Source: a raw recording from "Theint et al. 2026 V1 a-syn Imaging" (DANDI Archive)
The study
Lewy body dementias involve alpha-synuclein aggregates in cortical neurons and impaired visual perception. The authors inject primary visual cortex (V1) of Thy1-jRGECO1a mice with alpha-synuclein pre-formed fibrils, which seed aggregates, or a control solution, then image the awake mice through a cranial window over the following months.

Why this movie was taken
It is one of many recordings of spontaneous and visually evoked activity; nobody chose it for what it shows. Mouse 284, awake and head-fixed, 1 month after injection; fibrils or control is not stated. Two-photon imaging of upper-layer V1; depth not given. jRGECO1a brightens when neurons and their processes fire; it does not report aggregates. Left: fluorescence. Right: the same field as rise above each pixel's 30th percentile, black 0% to white +68%; faint flickering grain is photon noise. By protocol, gratings in one of 8 directions appear to the opposite eye for 1 s, with 3 s of gray between; onsets and directions are not in the file. The clip runs 0 to 59.6 s, 150 frames, each averaging 4 raw frames (0.4 s), so fast events are blurred. Pixels 1.1 µm. Frames are rigidly aligned; motion in depth and bleaching are uncorrected.

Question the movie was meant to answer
Which cells in this field change brightness while gratings are shown, when, and how often?

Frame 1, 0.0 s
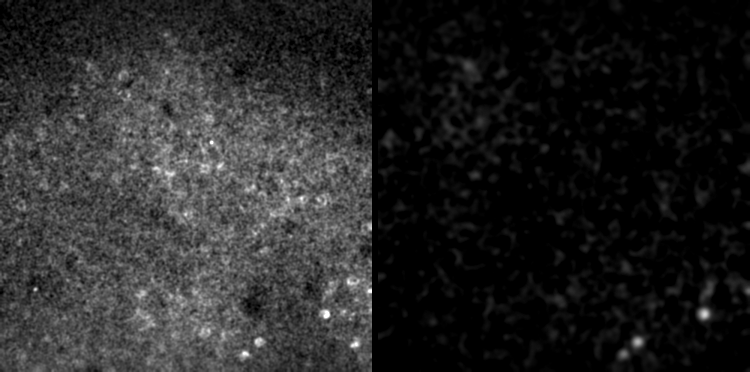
Upper-layer V1 is a sheet of excitatory neurons embedded in neuropil, the dense felt of dendrites and axons that gives the diffuse glow here. Thy1 drives jRGECO1a mainly in pyramidal cells; several appear as faint rings because the indicator fills the cytoplasm and is largely kept out of the nucleus, and the dark gaps are probably blood vessels. When a neuron fires, calcium enters through voltage-gated channels, binds the sensor and brightens it within a fraction of a second. Once firing stops the signal fades fast: in Thy1-jRGECO1a mice it halved in 0.11 to 0.18 s after a grating response (PMC6181368), so most of it can go within one 0.4 s frame. In mouse V1 many such neurons prefer particular grating directions, and locomotion and arousal scale their responses. The experiment asks whether seeded alpha-synuclein aggregates alter this activity, but this animal's treatment is unknown and aggregates are invisible here.

At this moment most of the network is near its own baseline. Three compact, soma-sized sources in the lower right, two of them neighbours, stand clearly above theirs, so these cells are probably firing or still clearing calcium from spikes before the clip began. The neuropil shows no field-wide rise, which argues against a strong population response now. One frame cannot say whether a grating drove these few cells or they are spontaneously active.

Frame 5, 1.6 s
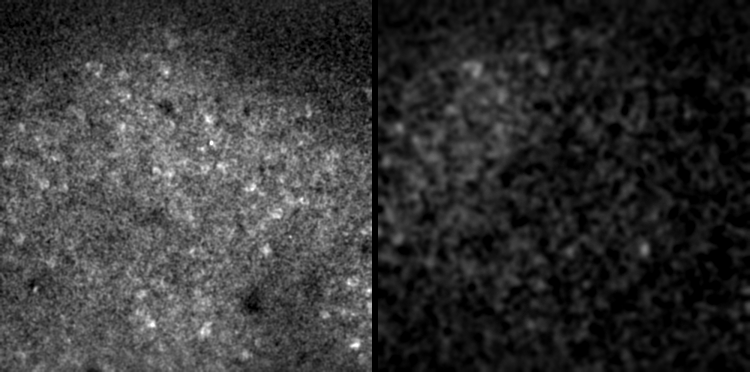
Activity passes between individual neurons rather than recruiting the whole sheet, and then the neuropil begins to rise. The three cells active at the start fall almost to baseline by 0.4 s, so they had probably stopped firing already and were clearing calcium, though a small shift in depth could also speed such a drop. One cell right of centre starts to brighten at 0.4 s, peaks at 0.8 s and is almost back to baseline by 1.6 s, as expected for a short burst of spikes. A few scattered cells join it at 0.8 s, and one at upper left peaks at 1.2 s.

By 1.6 s the upper-left neuropil has brightened diffusely while few somata stand out. This suggests that many dendrites and axons there are weakly active together, perhaps from visual input or a rise in arousal. Tissue movement in depth remains possible, and without stimulus times a grating response cannot be claimed.

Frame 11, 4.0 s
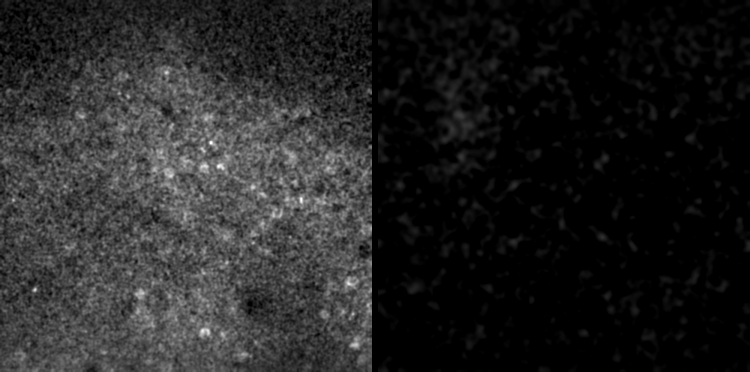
A brief wave of sparse firing passes through the network, then the sheet falls quiet. At 2.0 s four scattered somata brighten, including one near the centre and one below right of centre that was already slightly raised. They have faded by 2.4 s as the neuropil rises across most of the field, so the earlier upper-left rise has become broader. One lower-right neuron is bright at 2.4 and 2.8 s and still visible at 3.2 s, probably from a longer or stronger burst. An upper-left neuron jumps at 2.8 s, then decays over the next two frames, as expected for abrupt calcium entry and slower clearance.

By 4.0 s nearly the whole field lies at or below its baseline, with only a faint upper-left remnant. Shared excitatory drive or arousal has probably dropped, although so uniform a dimming could also come from a depth shift. The staggered peaks argue against one synchronous volley, but do not separate grating responses from spontaneous firing.

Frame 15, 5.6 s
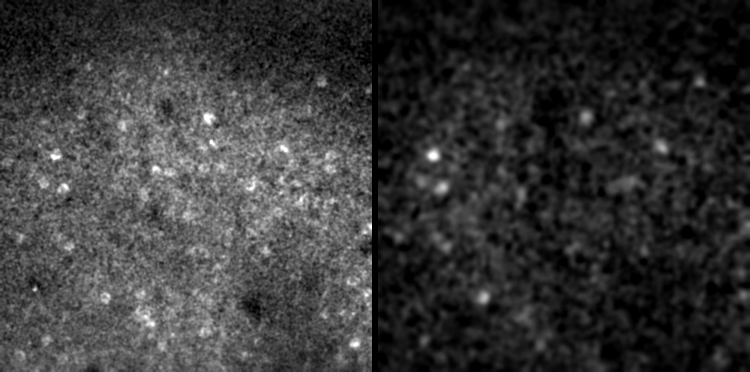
The network leaves its quiet state and recruits a new set of neurons, one after another. At 4.4 s almost every cell is at or below baseline. By 4.8 s the neuropil has risen modestly across most of the field, with faint somata at lower left and at right, so weak activity in many dendrites and axons accompanies the first cell responses. At 5.2 s two left-side neurons brighten strongly. By 5.6 s one has lost about half its signal, ordinary for calcium clearance after a short burst, while the other stays bright and a neighbour below it joins, as do cells near upper centre and at right. The lower-left neuron climbs over three frames, probably from repeated spiking.

Renewed shared input, from a grating or arousal, probably lets different cells cross threshold at different times. However, more somatic rings are also visible in the raw fluorescence by 5.6 s, so a depth shift may contribute. Neither timing nor cell identity yet establishes a grating response.

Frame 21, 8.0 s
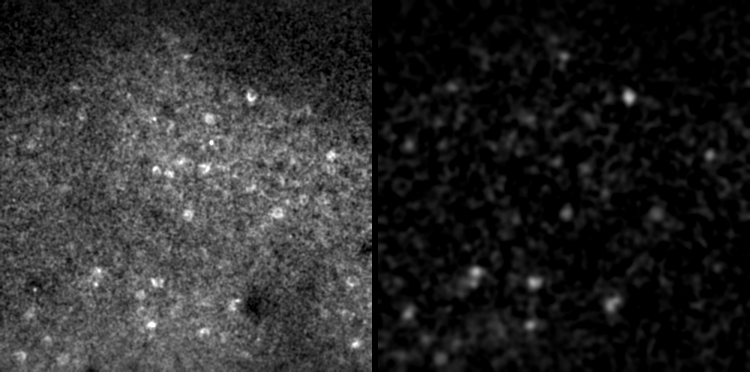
The active set turns over again: the left-side neurons fall silent, and individual cells elsewhere fire against a quieting background. By 6.0 s only the brightest left-side neuron is still clearly raised, and by 6.4 s it too has cleared. The lower-right neuron that fired from 2.4 to 3.2 s is active again from 6.4 to 7.2 s, peaking at 6.8 s, about one grating cycle later. At 7.2 s a neuron left of centre brightens abruptly alongside a weaker neighbour, stays bright at 7.6 s and is near baseline by 8.0 s. Its soma remains visible before and after, which favours a real calcium transient over movement through focus.

A looser group in the lower field rises at 7.6 s, and several of its cells persist at 8.0 s, when an upper-right neuron joins. Meanwhile the neuropil, still raised at 6.4 s, falls to baseline, so strong somatic firing need not accompany broad neuropil activity, weakening the earlier idea that shared input triggers each recruitment. The near-synchronous lower group could share visual or local input, but newly sharp rings there and elsewhere leave a depth shift possible.

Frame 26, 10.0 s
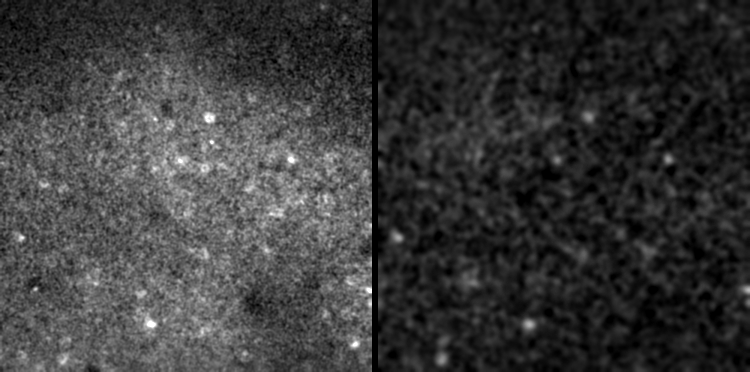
The neurons active at 8.0 s clear their calcium, a few others fire in sequence, and then the neuropil rises. The lower group and the upper-right neuron have dimmed by 8.4 s and are near baseline by 8.8 s. A neuron right of centre appears at 8.4 s, is strongest at 8.8 s and fades by 9.2 s. Another below centre brightens abruptly at 9.2 s and is only weak at 9.6 s, probably a short burst followed by calcium clearance. A left-edge neuron instead stays raised from 9.2 to 10.0 s, suggesting repeated spiking.

The neuropil rises faintly at upper left from 8.8 s, then across most of the field at 10.0 s, repeating the earlier upper-left-first order. Local axons and dendrites there may be recruited first by visual input or arousal. However, fewer sharp somatic rings are visible than at 8.0 s, so a depth shift may contribute. The rises so far do not establish a 4 s stimulus rhythm.

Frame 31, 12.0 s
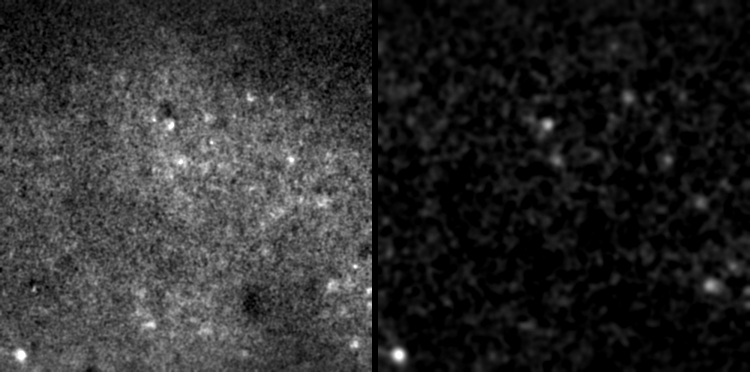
The neuropil rise peaks and collapses while individual neurons keep firing on their own schedules. At 10.4 s the neuropil is raised across most of the field, together with a lower-right group, one neuron in the lower field and a weaker pair near the centre. Most of these fade over the next one or two frames. The lower-right group includes the neuron that fired around 2.4 and 6.8 s, so it has now answered three times at about 4 s spacing, a first hint that gratings drive it. A neuron right of centre, already weakly raised, jumps at 10.8 s and stays bright through 11.6 s, probably through repeated spiking, then is nearly clear at 12.0 s. Another, above left of centre, climbs from 11.2 s to a peak at 11.6 s.

By 11.6 s only the upper-left neuropil remains raised, and by 12.0 s it too is at baseline, as after the first rise. That region may receive longer-lasting input, though uneven focus could mimic this. The lower-left corner neuron, modestly active at 10.8 s, fades and then brightens strongly at 12.0 s, suggesting a second burst. Its firing against quiet neuropil again separates single-cell output from broad local activity.

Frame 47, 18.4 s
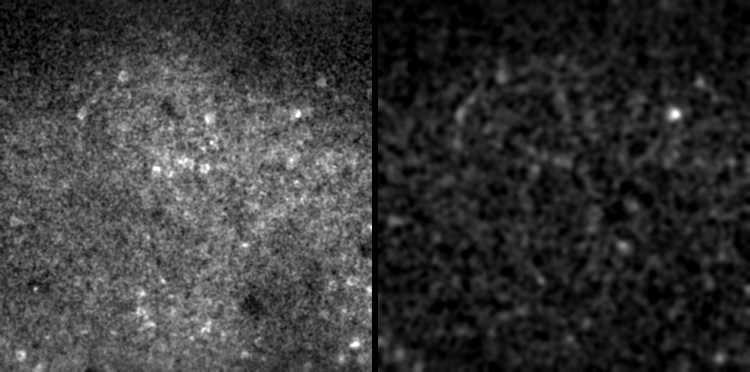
A few neurons fire repeatedly, and a brief shared rise at 14.4 s separates two spells of strong firing before weak activity spreads again at 18.0 s. The neuron above left of centre, raised at 12.0 s, clears by 12.8 s, peaks at 13.6 s, is silent at 15.2 s and fires again at 16.0 and 16.4 s. Just below it, a neuron active with it at 13.6 s becomes the brightest source at 16.4 s, stays strong through 17.2 s and clears by 18.4 s, probably a long, high-rate burst. These last responses come over quiet neuropil, further separating somatic firing from broad activity.

At 14.4 s the neuropil rises by about 7% and falls back by 15.2 s. The lower-right neuron that fired around 2.4, 6.8 and 10.4 s has its strongest response of this interval then, at 14.4 and 14.8 s, with weaker bursts around it at 12.0, 13.2 and 16.4 to 18.0 s. Four responses about 4 s apart suggest it follows the gratings.

At 18.4 s the neuropil is modestly raised, with an upper-right neuron clearly active. A faint arc at upper left could be an active process, but newly sharp structures also favour a depth shift.

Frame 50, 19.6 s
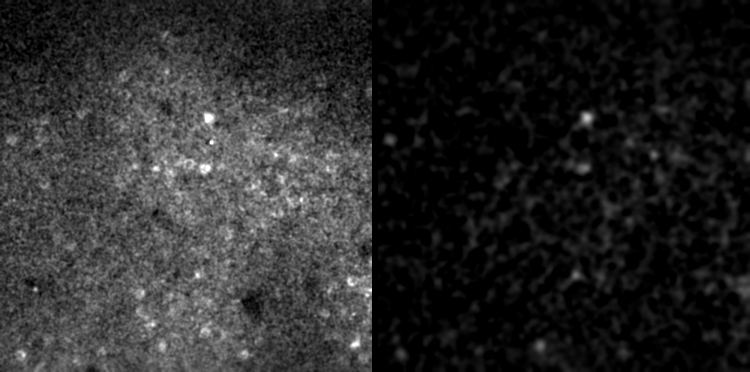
The modest neuropil rise carries a relay of short neuronal responses, then subsides while a neuron above centre fires. The upper-right neuron is already fading at 18.8 s, when two near neighbours just left of centre, a few cells to their right and a lower-right neuron brighten. By 19.2 s one of the two neighbours has cleared, the other is still raised and a cell below it joins. The lower-right neuron stays bright for both frames, then clears by 19.6 s, consistent with a longer burst.

At 19.6 s most neuropil, especially at upper left, is back near baseline. The neuron above centre brightens strongly, with a weaker one below it. Its soma was already visible, favouring calcium entry over movement into focus. This time the faint residual glow lies toward the right, weakening the idea that upper left always receives longer-lasting input. The upper-left arc has gone by 18.8 s, leaving soma-sized spots, so brief activity in a process or a depth shift both remain possible.

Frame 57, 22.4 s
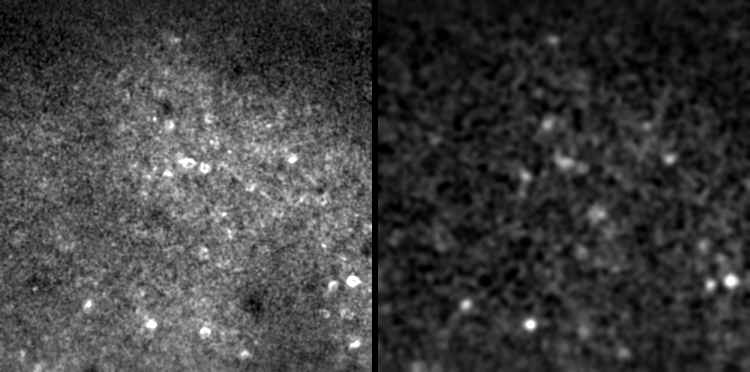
The network falls almost silent, then recruits mostly separate neurons before weak activity spreads through the sheet. The neuron above centre clears by 20.0 s, and nearly the whole field is at or below baseline through 20.4 s. At 20.8 s the weaker neuron beneath it brightens strongly, together with a lower-field neuron. By 21.6 s both remain raised while its right-hand neighbour and several left-side and upper cells are active; that neighbour and two left-side cells persist, dimmer, at 22.0 s.

At 22.4 s the neuropil rises by about 10% across most of the field, a lower-right pair brightens, and the lower-field neuron, near baseline at 22.0 s, is strongly active again, probably a second burst. The pair's left cell has now responded around 2.4, 6.8, 10.4, 14.4, 18.8 and 22.4 s, once in every 4 s cycle so far, so visual drive is the likeliest cause. The neuropil peaked near most of the same times, though its rise from 4.8 s came early and may reflect arousal or spontaneous activity. A thin process newly visible near the centre leaves a depth shift possible at 22.4 s.

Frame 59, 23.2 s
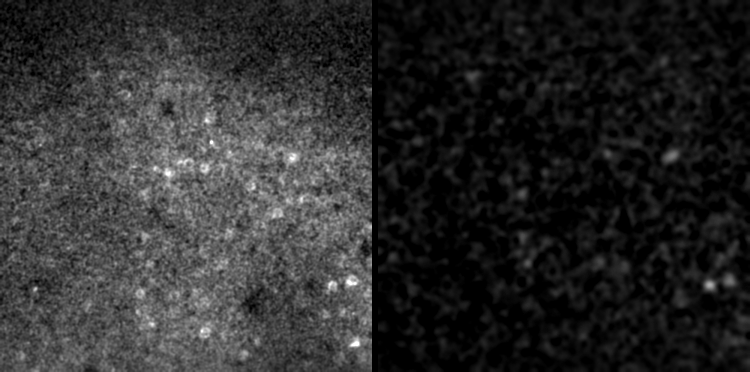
The shared rise ends quickly, leaving a few neurons with raised calcium in a quieting sheet. The neuropil halves by 22.8 s and is near baseline by 23.2 s, so shared drive has probably dropped.

The right-hand neuron of the lower-right pair stays strongly bright through 22.8 s and is weak at 23.2 s, consistent with a longer burst followed by clearance. Its left neighbour loses some signal at 22.8 s and then holds about the same level at 23.2 s, probably from a few more spikes, so the two do not simply share one time course. A neuron right of centre also remains raised throughout, fading slowly.

The lower-field neuron loses over half of its signal within 0.4 s, and the lower-left cell nearly all. Such drops fit calcium clearance, since jRGECO1a signals in Thy1 mice can halve in under 0.2 s (PMC6181368). The tissue may still have shifted briefly in depth at 22.4 s: a steady bright speck above centre dimmed in that frame and recovered at 22.8 s, as the thin central process disappeared. Movement may therefore have exaggerated the rise, but its decay needs no such cause.

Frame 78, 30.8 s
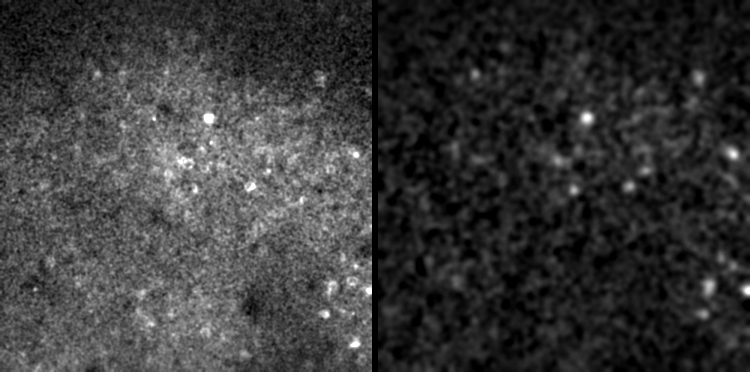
The network goes from near silence, through strong responses of a few neurons, to a wider set of active cells over raised neuropil. At 24.4 s almost every cell is at baseline except one at the right edge. At 24.8 s the neuron above centre and one right of centre brighten together, and a neuron left of centre peaks at 25.2 s as they fade. These come midway between responses of the lower-right pair, so they are probably spontaneous or follow the end of a grating. The pair's left cell fires again from 26.4 to 27.2 s over quiet neuropil; its partner joins only briefly at 26.8 s.

The neuropil rises from 28.4 s and stays raised at 29.6 and 30.8 s. A neuron right of centre is very bright at 29.6 and 30.0 s, then weaker. The neuron above centre is strong at 30.0 s, falls at 30.4 s and is strong again at 30.8 s, probably two bursts. Right-side cells and the pair's left cell join at 30.4 to 30.8 s.

The 28.4 s rise is out of step with the 4 s cycle and may reflect arousal, but its 30.8 s peak and the left cell's two responses keep step. Rings lost and gained elsewhere by 30.8 s suggest that a depth shift contributes.

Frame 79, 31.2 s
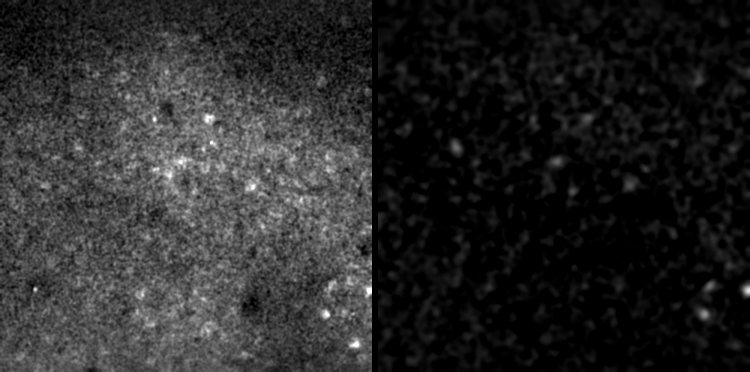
The raised activity collapses across nearly the whole sheet within 0.4 s, leaving a small lower-right group with raised calcium. The neuropil falls to baseline, and the neuron above centre drops from one of the strongest signals to a weak remnant. The right-side neuron level with it is almost lost from the raw fluorescence, and the left cell of the lower-right pair loses about half its signal.

These losses are steep but within reach of calcium clearance, because jRGECO1a signals in Thy1 mice halve in under 0.2 s once firing stops (PMC6181368). The simplest reading is that many cells stopped spiking together, as when a shared drive ends. Several somata near the centre also lose their sharp outlines, so a small depth shift may add to the fall.

A neuron at the lower-right edge stays strongly bright, and the cell just below the pair's left member remains raised, so continued spiking probably sustains them. The abrupt end does not time a grating by itself, but the left cell's latest response again falls about 4 s after its previous one.

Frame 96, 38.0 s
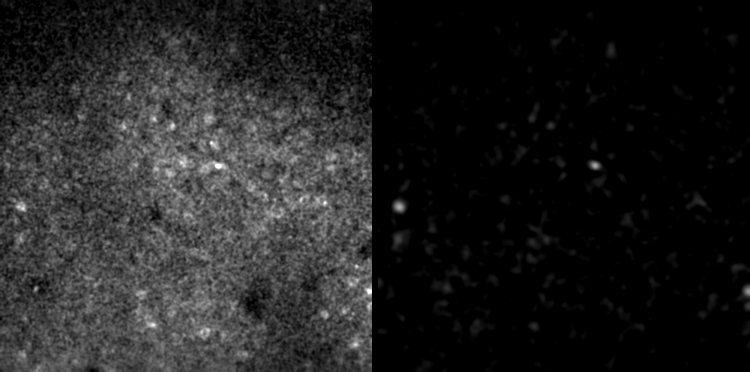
The network falls silent, passes through another spell of weak shared activity, then sinks to its quietest state of the clip so far. By 32.4 s the lower-right group has cleared and nearly every cell is at or below baseline. The neuropil rises abruptly at 32.8 s, with a left-side neuron very bright, peaks at 33.2 s and is still modestly raised at 33.6 s, when a lower-left neuron is bright and a neuron right of centre is joined by a faint strand that could be an active process. The left cell of the lower-right pair is active again from 34.4 to 35.2 s. At 35.6 s one upper-right neuron is very bright, and by 36.0 s it has lost most of its signal, probably a strong burst followed by calcium clearance. By 37.2 s almost the whole field is below baseline.

At 38.0 s a left-side neuron, a small central source and the lower-right edge cell stand out. Shared input or arousal may have driven the 32.8 s rise, which comes about 2 s too early for the 4 s cycle, whereas the pair's left cell again fires on its usual schedule. Sharper rings at 33.6 s, and a thin process beside the central source now, leave a depth shift possible.

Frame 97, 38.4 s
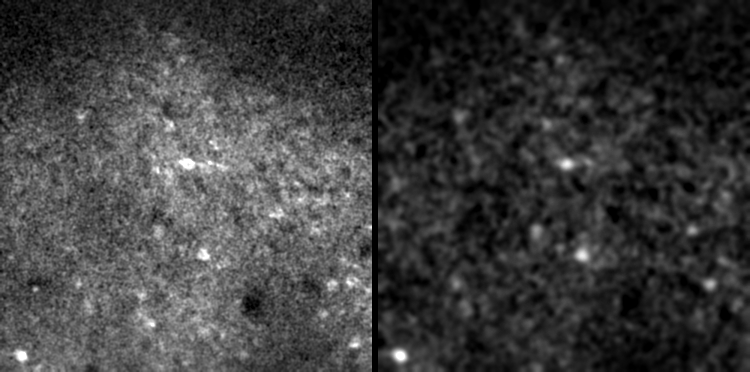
Strong shared activity returns across the sheet as the set of bright cells changes almost completely within 0.4 s. The neuropil jumps from below baseline to about 10% above it nearly everywhere. The lower-left corner neuron becomes one of the brightest sources, a neuron below centre brightens strongly, and the left cell of the lower-right pair fires again about 4 s after its last response. Visual input probably drove several cells to spike together, and the corner soma was already faintly visible, which favours real calcium entry there.

The small central source seen at 38.0 s dims, and a neuron about 30 µm to its left lights up instead, the same soma that dominated at 16.4 s. A thin process now links the two places. The left-side neuron and the lower-right edge cell fade in the same step, which calcium clearance alone can explain. However, the steady bright speck above centre dims sharply in this frame, as at 22.4 s, so the tissue probably also shifted slightly in depth and may have enlarged the wider rise.

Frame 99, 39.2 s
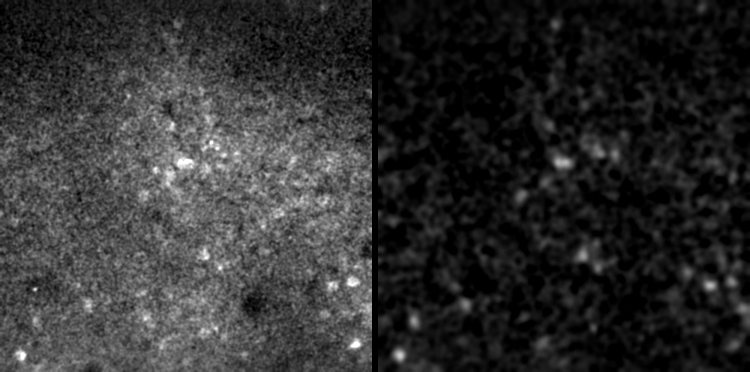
Several neurons hold their calcium for a second frame, then begin clearing it together as activity across the sheet ends. At 38.8 s the neuropil peaks, the lower-left corner neuron and the neuron below centre remain strong, and the central neuron brightens further. All three are dimmer but still clearly raised at 39.2 s, while the neuropil drops to near baseline. Their partial decline fits calcium clearance after a shared brief burst better than sudden loss of focus, which strengthens the case for real activity at 38.4 s.

The central neuron stays compact and in place after the thin process disappears, as expected of a soma. The right cell of the lower-right pair joins its neighbour at 38.8 s, and weaker sources stand out at lower left, though changing detail near the centre leaves some depth shift likely.

The pair's left cell stays raised for all three frames, about as long as a grating. It has now responded once in each of ten successive 4 s cycles, from 2.4 s on, which makes visual drive very likely for this cell. The neuropil follows the same rhythm less strictly, with several extra rises in between.

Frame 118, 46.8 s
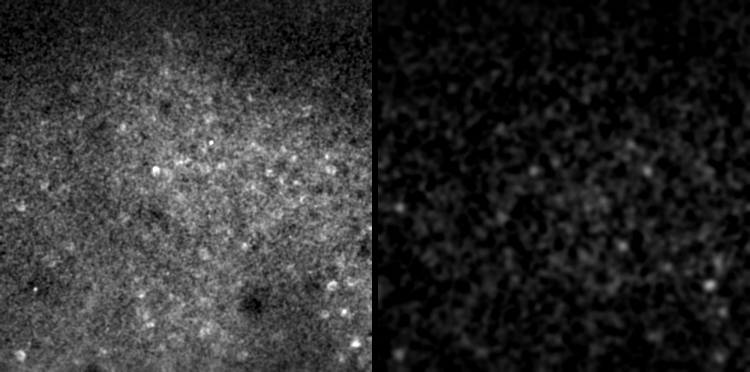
A few neurons take turns firing strongly, and weak activity returns across the sheet only after the strongest has largely cleared. By 40.4 s the lower-left corner neuron is near baseline, while the neuron below centre stays raised beside a newly active neighbour. A cell just beneath the small upper dark gap, raised at 40.4 s, peaks at 41.6 s, when the central neuron also fires again, compact and without the thin process.

Both are silent at 43.2 s. At 44.0 s the lower-left corner neuron and its neighbour fire together, and a neuron left of the central one strengthens. At 45.2 s a cell at the lower-right border is bright. The neuron left of the central one stays at its brightest from 45.2 to 46.0 s, probably from prolonged or repeated spiking, while the neuropil remains near baseline.

By 46.8 s it is weak, as expected for calcium clearance, and the neuropil is slightly raised, with the left cell of the lower-right pair active again. That is 8 s after its response at 38.4 to 39.2 s, on the 4 s cycle. In the cycle between, around 42.4 s, it brightens only faintly and the neuropil barely moves, so this response can fail or weaken on single trials.

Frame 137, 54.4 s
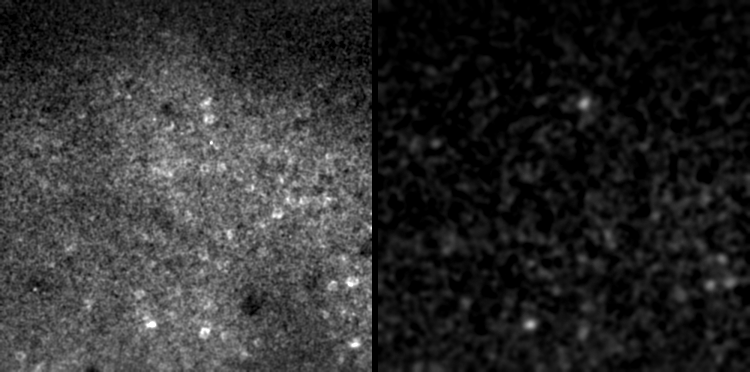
The network keeps rotating its active neurons, with the strongest firing against fairly quiet neuropil. Nearly everything is silent at 48.0 s; at 48.8 to 49.2 s the neuropil is modestly raised, with scattered upper and right-side cells active. It rises again to a peak at 51.2 s, when the central neuron is bright, and falls by 51.6 s. A neuron right of centre, weakly raised at 49.2 s and near baseline at 50.4 s, is very bright at 52.0 s and almost clear by 53.2 s, probably a strong burst followed by clearance. A neuron below centre is brightest at 52.8 s and still strong at 53.2 s. The lower of the two cells above centre is active then and the upper is stronger by 54.4 s, reversing their earlier order, so no fixed relay links them.

The left cell of the lower-right pair is raised at 46.8, from 50.4 to 51.2 and, weakly, at 54.4 s, and near baseline in between. It has kept this 4 s spacing since 2.4 s, with only the response around 42.4 s too weak to count. The gratings very probably drive it. The 48.8 s neuropil rise, by contrast, falls between its responses and is probably spontaneous or arousal-linked.

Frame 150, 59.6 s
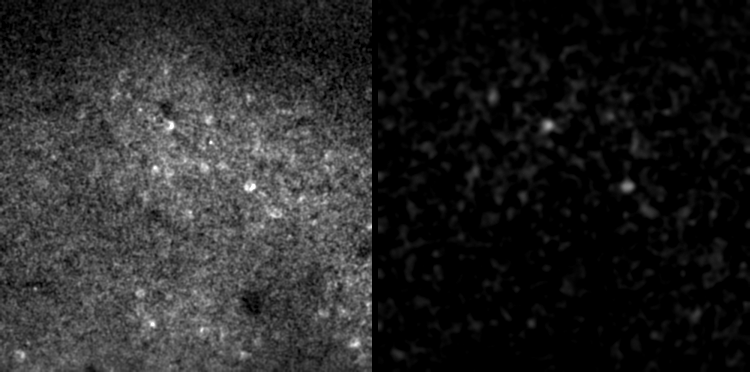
The network ends the clip as it ran throughout, with strong firing passing between single neurons and only brief spells of weak shared activity. The left cell of the lower-right pair peaks at 54.8 s and is fading by 55.2 s. At 56.0 s the neuropil is modestly raised and a neuron right of centre is very bright, as it was at 55.6 s. Its ring was already visible, which favours real calcium entry, and by 56.8 s it has almost cleared.

Its upper-left neighbour climbs from 56.0 s to a plateau at 57.2 to 58.0 s, suggesting repeated spiking, and is joined then by the lower cell above centre. It is near baseline at 58.8 s and moderately active again at 59.6 s, either a new burst or a passing depth shift. The cell beneath the small upper dark gap also fires at 59.6 s, against quiet neuropil.

The left pair cell is active again from 58.4 to 59.2 s, 4 s after its last response. It has responded clearly in 14 of the clip's 15 four-second cycles, for about 1.2 s each time. That regularity makes visual drive very likely, though without grating onsets its latency and direction preference remain unknown.

